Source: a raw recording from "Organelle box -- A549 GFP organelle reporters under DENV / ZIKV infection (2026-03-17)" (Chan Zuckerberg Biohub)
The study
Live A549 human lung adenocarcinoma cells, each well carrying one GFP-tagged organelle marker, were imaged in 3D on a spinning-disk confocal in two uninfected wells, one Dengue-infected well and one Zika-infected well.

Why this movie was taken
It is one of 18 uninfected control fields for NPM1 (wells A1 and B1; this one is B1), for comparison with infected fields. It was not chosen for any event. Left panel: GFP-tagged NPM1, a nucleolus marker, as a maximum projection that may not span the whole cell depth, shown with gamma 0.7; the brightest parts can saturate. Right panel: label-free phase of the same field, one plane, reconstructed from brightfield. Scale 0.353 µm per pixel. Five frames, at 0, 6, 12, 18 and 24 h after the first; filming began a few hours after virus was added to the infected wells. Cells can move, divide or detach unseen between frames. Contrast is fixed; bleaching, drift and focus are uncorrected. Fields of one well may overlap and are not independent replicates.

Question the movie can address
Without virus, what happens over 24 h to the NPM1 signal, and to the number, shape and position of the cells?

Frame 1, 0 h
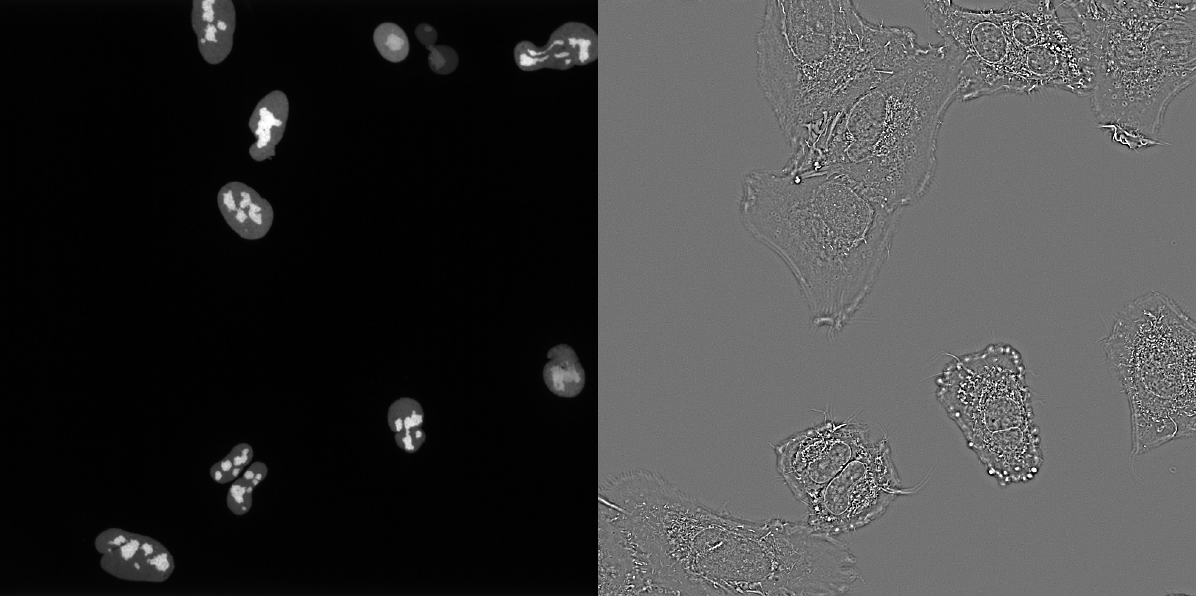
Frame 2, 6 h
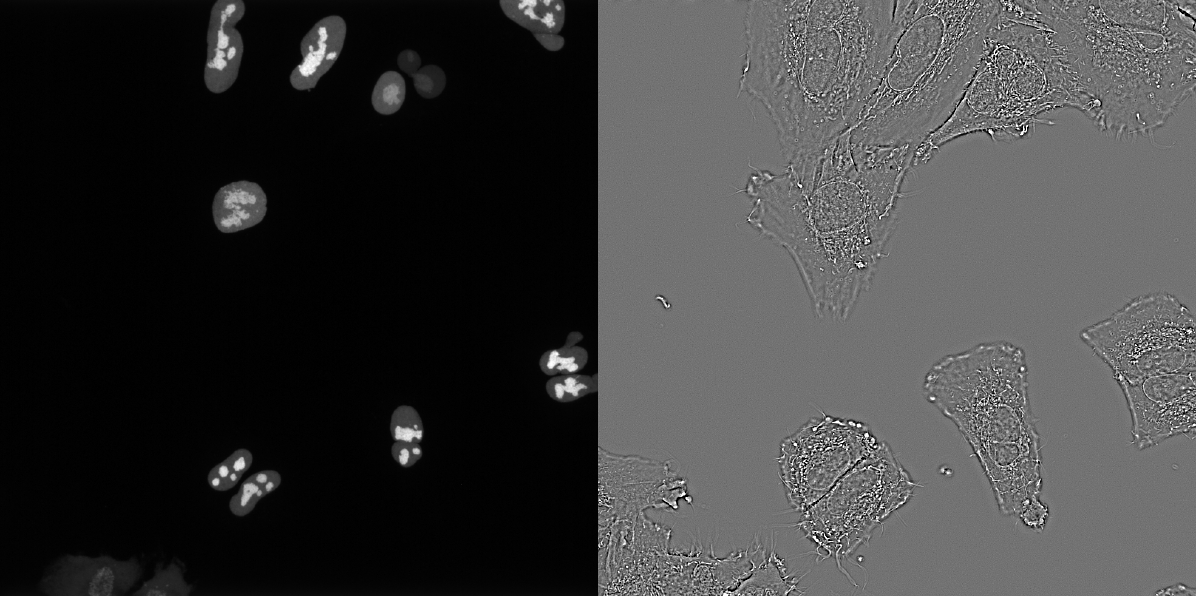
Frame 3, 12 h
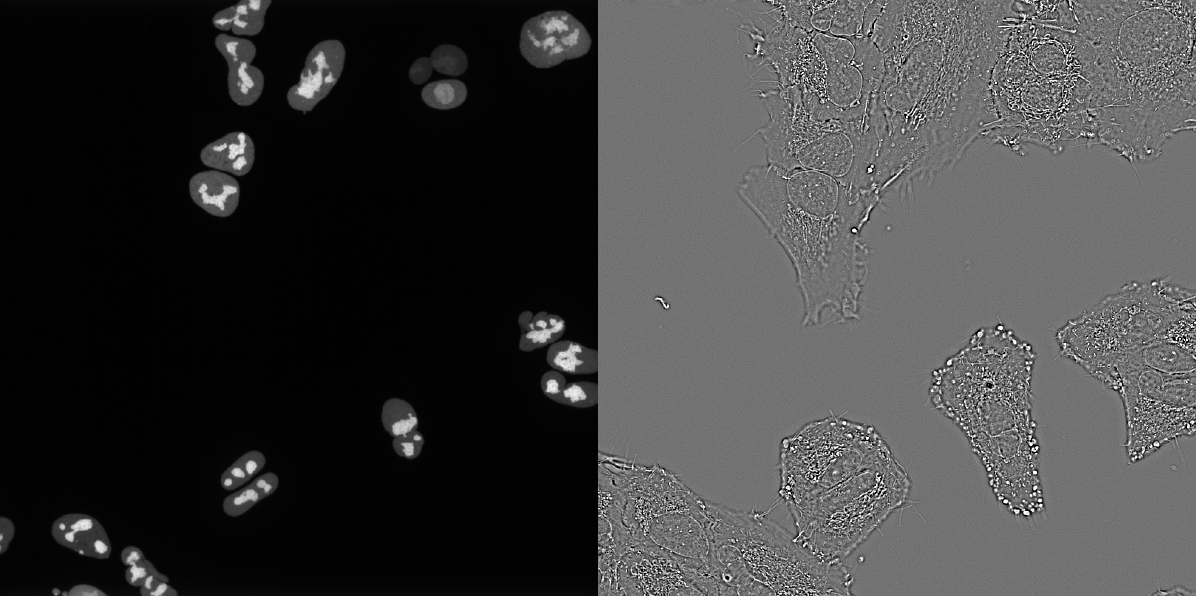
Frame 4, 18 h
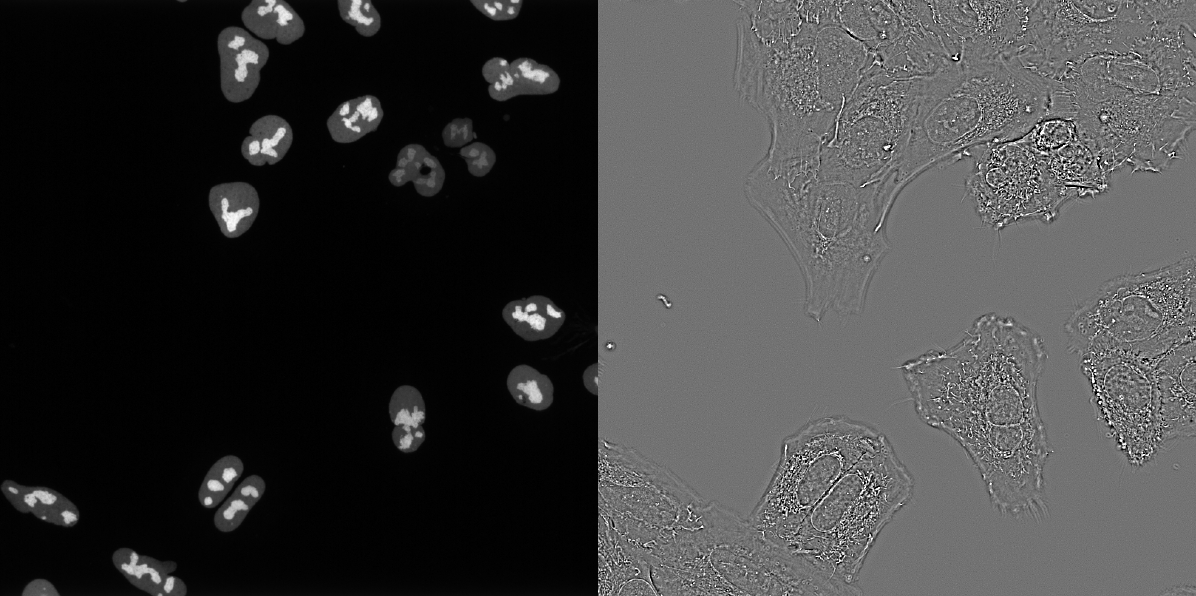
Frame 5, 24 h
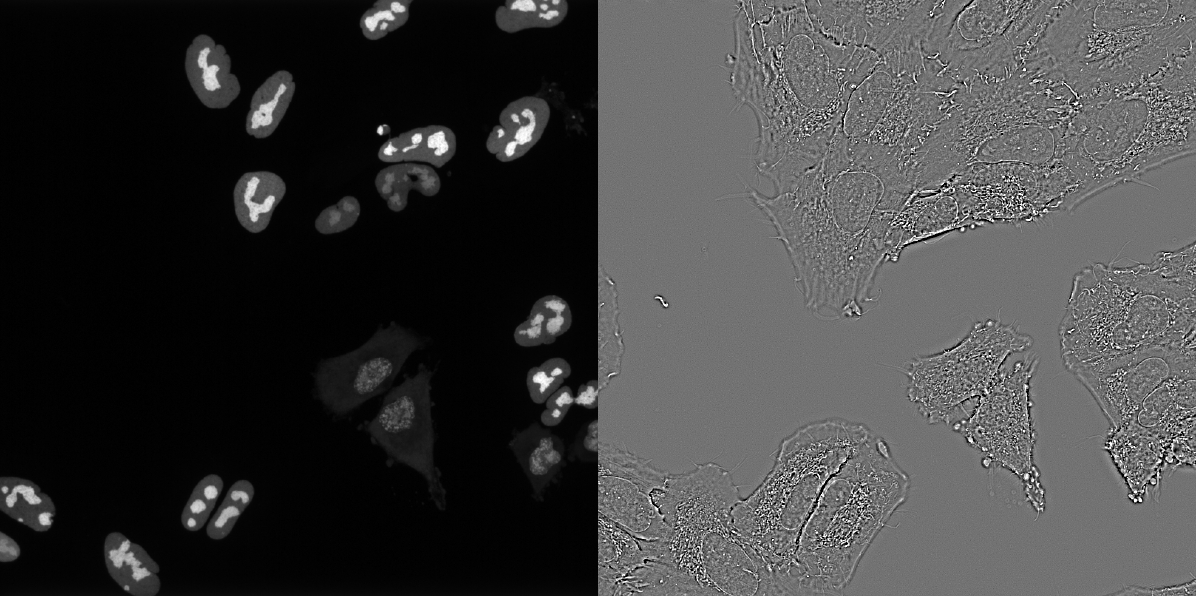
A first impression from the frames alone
Dim, frayed nucleoli repeatedly come one frame before a division-like change. Seen: four nuclei with faint or granular, fragmented nucleoli are each replaced by the next frame, three of them by two nuclei or two cells, and the upper-right one by nearby bright nuclei of uncertain origin. The central nucleus is the clearest: its separate compact nucleoli become rounder-nucleus, granular bands at 6 h, then two nuclei with compact nucleoli at 12 h. Known: nucleolar proteins leave early in prophase and mitotic kinases lower NPM1 binding. Inference: brief prophase should rarely be caught at 6 h sampling, so loosening may begin in G2. It could then predict division from NPM1 alone, and could be mistaken for virus-induced nucleolar stress in infected wells. The lower-edge nucleus was compact and bright one frame before its probable division, so the state must be shorter than 6 h in at least some cells.

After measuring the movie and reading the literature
Ragged nucleoli sometimes precede cell division
In four films of uninfected human lung cancer cells, five of seven nuclei with dim, ragged nucleoli were followed six hours later by two nuclei (three of them well inside the picture), but at least seven other dividing cells looked normal or nearly so one frame earlier, so the sign is probably a short lead-in to division and its start in G2 is untested.

The tests that matter most are missing or weak. Fates were not scored blind, the criterion was chosen on the same cells, and no marker separates G2 from prophase. Applied to two infected movies, the criterion flagged seven nuclei; one clearly became two, two appeared to stay single and four could not be followed. Prediction of division is therefore suggested, not established.

Nucleoli come apart when cells divide. The first reader noticed dim, frayed NPM1 bodies one frame before division. Two of the four named cells fit. In the central nucleus the nucleolar-to-nucleoplasmic ratio falls from 3.5 to 2.5, nucleoplasm rises slightly, edges soften, and the next frame has two nuclei with sharp nucleoli. The right-edge nucleus behaves alike, at the edge. The upper-right nucleus is frayed, but its likely successor is single. The isolated cell divided after only mild dimming.

Across four control movies from two wells, eight nuclei meet the criterion. Of seven with a later frame, five are followed by two nuclei, three inside the field and two at an edge; two are ambiguous. About 12 divisions were counted among some 215 unflagged nuclei.

The sign misses many divisions: at least seven mothers were compact or nearly so one frame before fresh daughters. Frayed mothers gave daughters with rebuilt nucleoli, as expected if fraying lies closest to mitosis, but haze is also how the other divisions were recognised, and there are exceptions. The miss rate implies roughly two hours (0.7-4.3 h), the rarity of the state about one. A 20-minute prophase fits poorly; an hour-long one, or undercounted divisions, would fit.

Lookalikes matter. A separate population keeps low contrast over hours without dividing, new daughters are granular, and one large nucleus dimmed slowly over 24 h without dividing. The maximum projection may miss nucleoli lifted by rounding; raised nucleoplasm argues against this but does not exclude it.

The appearance also occurs in a Zika field, where one such nucleus clearly became two, so it need not signal virus. Whether virus also causes it was not tested.

No paper accompanies the data. The nearest paper opened is chicken-cell proteomics showing NPM1 leaving chromatin in earliest prophase. What remains new is small: a view of probably the same process in living A549 cells. A G2 start was not found in print in a limited search and remains untested.

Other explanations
(a) Ordinary or slow prophase only, no G2 component: not excluded, about 50% within the pre-mitotic reading. For: seven compact mothers <6 h before division and the prevalence estimate near 1 h. Against: many caught for a 10-20 min state.
(b) Stable low-partition cells: true of a separate population, not the flagged cells. U/N is bimodal; 45 control nucleus-frames lie below 2.3, many persisting without dividing, so ratio alone misleads.
(c) Fresh daughters mistaken for frayed mothers: a real confounder (granular, U/N about 2-3.9, haze, small pairs), largely removed by haze and size filters.
(d) Nucleolar stress or slow non-mitotic decline: about 15%. One large other3 nucleus drifts 4.5, 3.8, 3.5, 3.7, 3.2 over 24 h without dividing; one flagged ZIKV and one flagged DENV nucleus appear single next frame.
(e) Projection: the archive's maximum projection may not span the cell. If a rounding nucleus lifts its nucleoli out of range they would look dim and soft-edged with no molecular change: about 15%. Against: nucleoplasm preserved or raised and visible fragmentation. Cannot be tested without the stack. Size reduction and display coding could soften edges but act on all nuclei alike. The 6 h sampling hides the order of events and makes fates depend on matching.

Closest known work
PMC8823707 (nearest; opened in passages): chicken DT40 CDK1-as cells; nucleolar processing factors and NPM1 move off chromatin in earliest prophase, the authors say long before visible nucleolar change in late prophase/prometaphase. Same: NPM1 leaves early on the way into mitosis without stress. Differs: proteomics after synchronised release, minutes, no human single-cell NPM1 imaging. Left as new: only a light-microscope view in A549 of nuclei with loosened NPM1 one 6 h frame before two nuclei, with a loosely estimated duration.
PMC7397901 (opened in passages): nucleolar proteins, including rim proteins, go to the chromosome periphery in mitosis; no pre-mitotic NPM1 time course in the passages.
PMC10723795 (opened in passages): nucleolar normality score for drug stress; a CDK1 inhibitor was not a hit; no pre-mitotic state in the passages.
PMC12008674 (abstract only): CDK1 and PLK1 rise gradually through G2, a plausible cause; nucleolus not mentioned.
PMC5133708 (abstract only): NPM1 translocation as a hallmark of nucleolar stress, which this could mimic.

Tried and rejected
U/N ratio alone: rejected, because a persistent low-ratio population and fresh daughters fall below or overlap the range. Folded nuclei such as other2 f3 #10 (3.07, sharp 0.40) are in the ratio range but sharp-edged and did not divide. Halving of summed signal as a division test: rejected, since maximum projection is not conserved (central mother 629; daughters 537 and 539). Automatic splitting of touching or lobed nuclei was unreliable, so fates were assigned by eye from GFP plus phase, not blind. Infected movies as a held-out test: 7 flagged, 1 clear division, 2 apparent non-divisions, 4 not assignable, so prediction was not confirmed.

